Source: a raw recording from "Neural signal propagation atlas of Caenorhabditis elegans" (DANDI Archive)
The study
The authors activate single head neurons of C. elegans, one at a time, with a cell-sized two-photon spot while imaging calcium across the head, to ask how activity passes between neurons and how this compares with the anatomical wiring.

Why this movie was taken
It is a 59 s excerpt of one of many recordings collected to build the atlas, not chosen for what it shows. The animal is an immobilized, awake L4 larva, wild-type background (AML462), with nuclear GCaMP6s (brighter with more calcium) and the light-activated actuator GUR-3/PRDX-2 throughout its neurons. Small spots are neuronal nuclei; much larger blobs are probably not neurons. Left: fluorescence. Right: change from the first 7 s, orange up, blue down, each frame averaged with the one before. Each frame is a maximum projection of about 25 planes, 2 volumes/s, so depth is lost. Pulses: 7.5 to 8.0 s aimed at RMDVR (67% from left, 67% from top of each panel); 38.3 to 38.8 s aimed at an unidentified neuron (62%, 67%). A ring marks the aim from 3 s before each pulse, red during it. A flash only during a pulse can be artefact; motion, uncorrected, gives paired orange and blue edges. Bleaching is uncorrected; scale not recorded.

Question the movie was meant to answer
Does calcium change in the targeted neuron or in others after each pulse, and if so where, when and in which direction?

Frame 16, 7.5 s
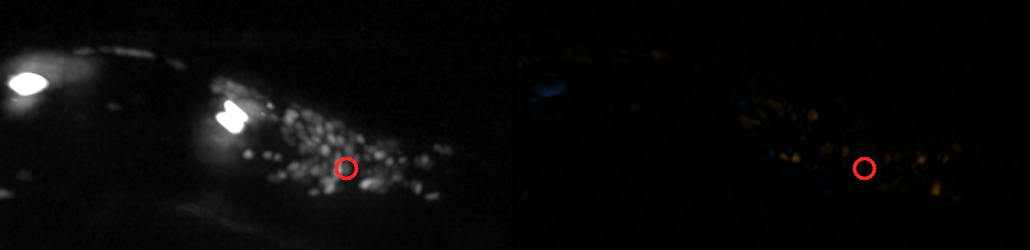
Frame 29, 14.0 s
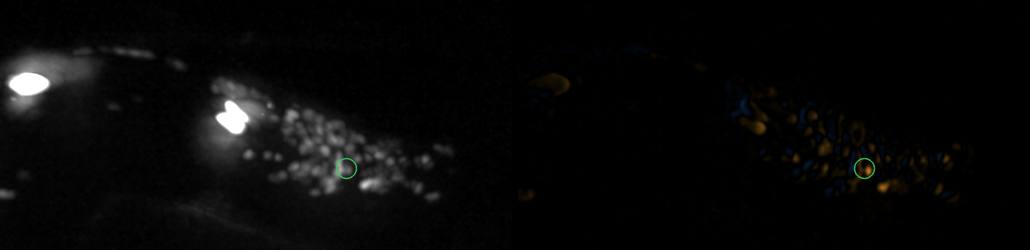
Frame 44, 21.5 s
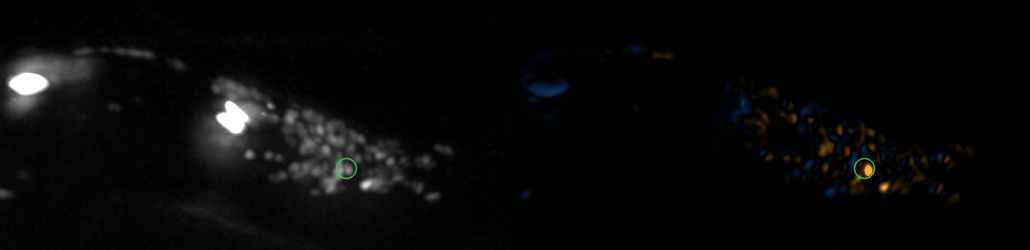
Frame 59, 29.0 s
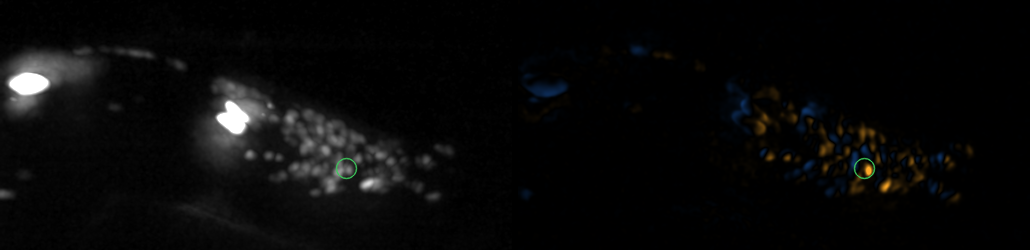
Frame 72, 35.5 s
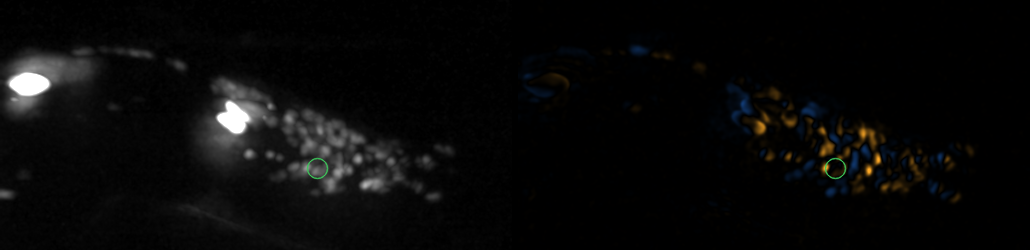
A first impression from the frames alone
RMDVR-site calcium ignites seconds after the pulse, climbs in steps, and outlasts it by about 30 s before recovering. Seen: the targeted site stays near its early level through the 7.5-8.0 s pulse until about 12 s, is clearly raised at 13-14 s, climbs in steps to about four times its early brightness near 23 s, wavers while falling, and is near its early level by about 46 s. The gain stays compact and fixed, so displacement alone is unlikely. Known: GCaMP6s decays within seconds, and RMD neurons are reported to have bistable potentials. Inference: subthreshold drive from slow GUR-3/PRDX-2 signalling could have tipped the cell late into a regenerative active state that later ended. A spontaneous event, or a network event that recruits RMDVR, fits too.

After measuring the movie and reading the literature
Targeted neuron brightens seconds late, then slowly recovers
In one trial, the worm neuron targeted by a half-second laser pulse began a slow calcium rise about four to five seconds later, peaked about 15 s after the pulse and faded over the next 20 s; 3 of 8 pulses in other worms also gave a rise that began about four to six seconds late.

The tests that would decide cause and mechanism cannot be run: there is one RMDVR pulse, no repeat, no actuator-free control and no voltage. What follows is one nucleus in one trial.

Seen: the nucleus at the RMDVR aim site stays near baseline through the pulse, apart from slow creep of about 1 count/s that began before it. It leaves baseline 3.7-5 s after pulse start, reaches half-maximum at 9.2 s, peaks near +15.5 s at over four times baseline and fades with a time constant near 9 s to slightly above its start. The reported steps are one shoulder and one jump near 22 s, present in both sweep directions. The peak does not move and nothing there saturates.

Is it tied to the pulse? In this movie, 2 of 2 aimed nuclei showed the largest rise of 60 after their own pulse, and 0 of 81 decoy windows chosen by the same rule matched them. That favours a stimulus response. Against it: across five movies only 6 of 10 aimed sites ranked first, AVEL and OLQVL did not respond clearly, and in the movie without stimulus records 2 of 102 decoy windows exceeded 3x. A ventral nucleus was already climbing before the pulse and reached half-maximum 4.5 s before the target, so network recruitment remains possible.

Is the delay a sign of bistability? It need not be. With spots kept near the aim, 3 of 8 pulses in other worms also began 4-6 s late (AVG, BAGL and one unnamed cell), 2 of 8 began sooner and 3 of 8 gave no clear onset. The AVG onset may be blurred by motion. Two of four first pulses elsewhere, AVG and RIG, outlasted RMDVR's response at half-maximum. The sample is too small to call this the rule for the actuator. RMD plateaus and a bistable model are in print, but the gradual decay does not require them, and the 22 s jump is unexplained.

Could image processing make it? Maximum projection could mix in a nucleus at another depth, and the flank of a bright neighbour rose about 12%. Two-frame averaging affects only the right panel and would shift timing by about half a second; my traces use the left panel. The excerpt ends at 59 s, which hides earlier spontaneous activity of this cell and truncates second-pulse responses. None of these readily makes a fixed fourfold rise.

The nearest opened paper, the source, defines such autoresponses and notes that they vary; only this individual time course was not found there. Verdict: observation confirmed; mechanism cannot be told.

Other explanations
1) Late tipping of RMDVR into a regenerative or bistable state, about 10%. For: latency, the 22 s jump, plateaus reported for RMD. Against: similar latency in 3 of 8 pulses to other targets; gradual ~9 s decay. Untested: all-or-none amplitude.
2) Network recruitment, about 12%. For: the ventral nucleus at 367,184 leads, already climbing before the pulse (1.25 counts/s; 136, 143, 159 then 209 counts) and reaching half at +4.7 s against +9.2 s; several nuclei step up near 13-15 s; 8 of 40 decoys rose >1.5x after pulse 1. Against: all are much smaller in ratio.
3) Spontaneous event in the target, about 8%. For: large rises without a matching aim occur (3182: 2 of 102 windows >3x; AVEL movie: 10 and 5 of 44 >3x). Against: 0 of 81 decoy windows in this movie exceed 1.84x.
4) Motion, focus or a neighbouring nucleus, about 5%. The bright neighbour's flank at 340,171 also rises, 156 to 173-175 counts, perhaps a small response or displacement; depth is lost, so the brightened cell could be adjacent to RMDVR.

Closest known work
Nearest opened: PMC10632145 (opened in part), same strain, pulse and autoresponse concept. Left as new: only this single RMDVR time course (onset, 22 s jump, decay), not found in the text read.
PMC11228852, TWISP (opened in part): same strain and actuator; says GUR-3-dependent transients have rise and fall times similar to odour-evoked ones and that the mechanism is unsettled; no RMDVR trial seen.
PMC9521893 (opened in part): GUR-3 or LITE-1 with PRDX-2 in I2 and PHA; PHA soma light responses stronger and longer than I2; native neurons, no two-photon targeting.
PMC6602206 (opened in part): models RMD plateaus and a depolarised state after current injection, matching published recordings; voltage, not calcium, and no seconds-late onset in the passages read.
PMC7704255: not opened; search summary mentions RMD plateau potentials.

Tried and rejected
Motion alone: peak stationary, small drift. Laser flash: about +8-10 counts at 7.5-8.0 s, long before the rise. Sweep-direction artefact for the jump: both parities show it. Saturation: none.
Withdrawn from my first draft: that the left neighbour did not change (its flank at 340,171 rose about 12%; pixels outside the ring did not); that late long responses are general across neuron classes (now 3 of 8 other pulses); and a check onsets from spots far off aim (BAGL 7.6 px, OLQVL 9.2 px, AVG-worm second target 12 px), replaced by centre-restricted values. The AVG trace also dips just before its rise and drops out later (a check plot), so its 5.4 s onset may be partly motion. The wandering tracker in a check gave a pre-pulse rise for the target (about 50 to 75 counts), probably by sliding toward the bright neighbour; fixed ROIs show a smaller creep. Literature searches found no report of late RMD ignition.

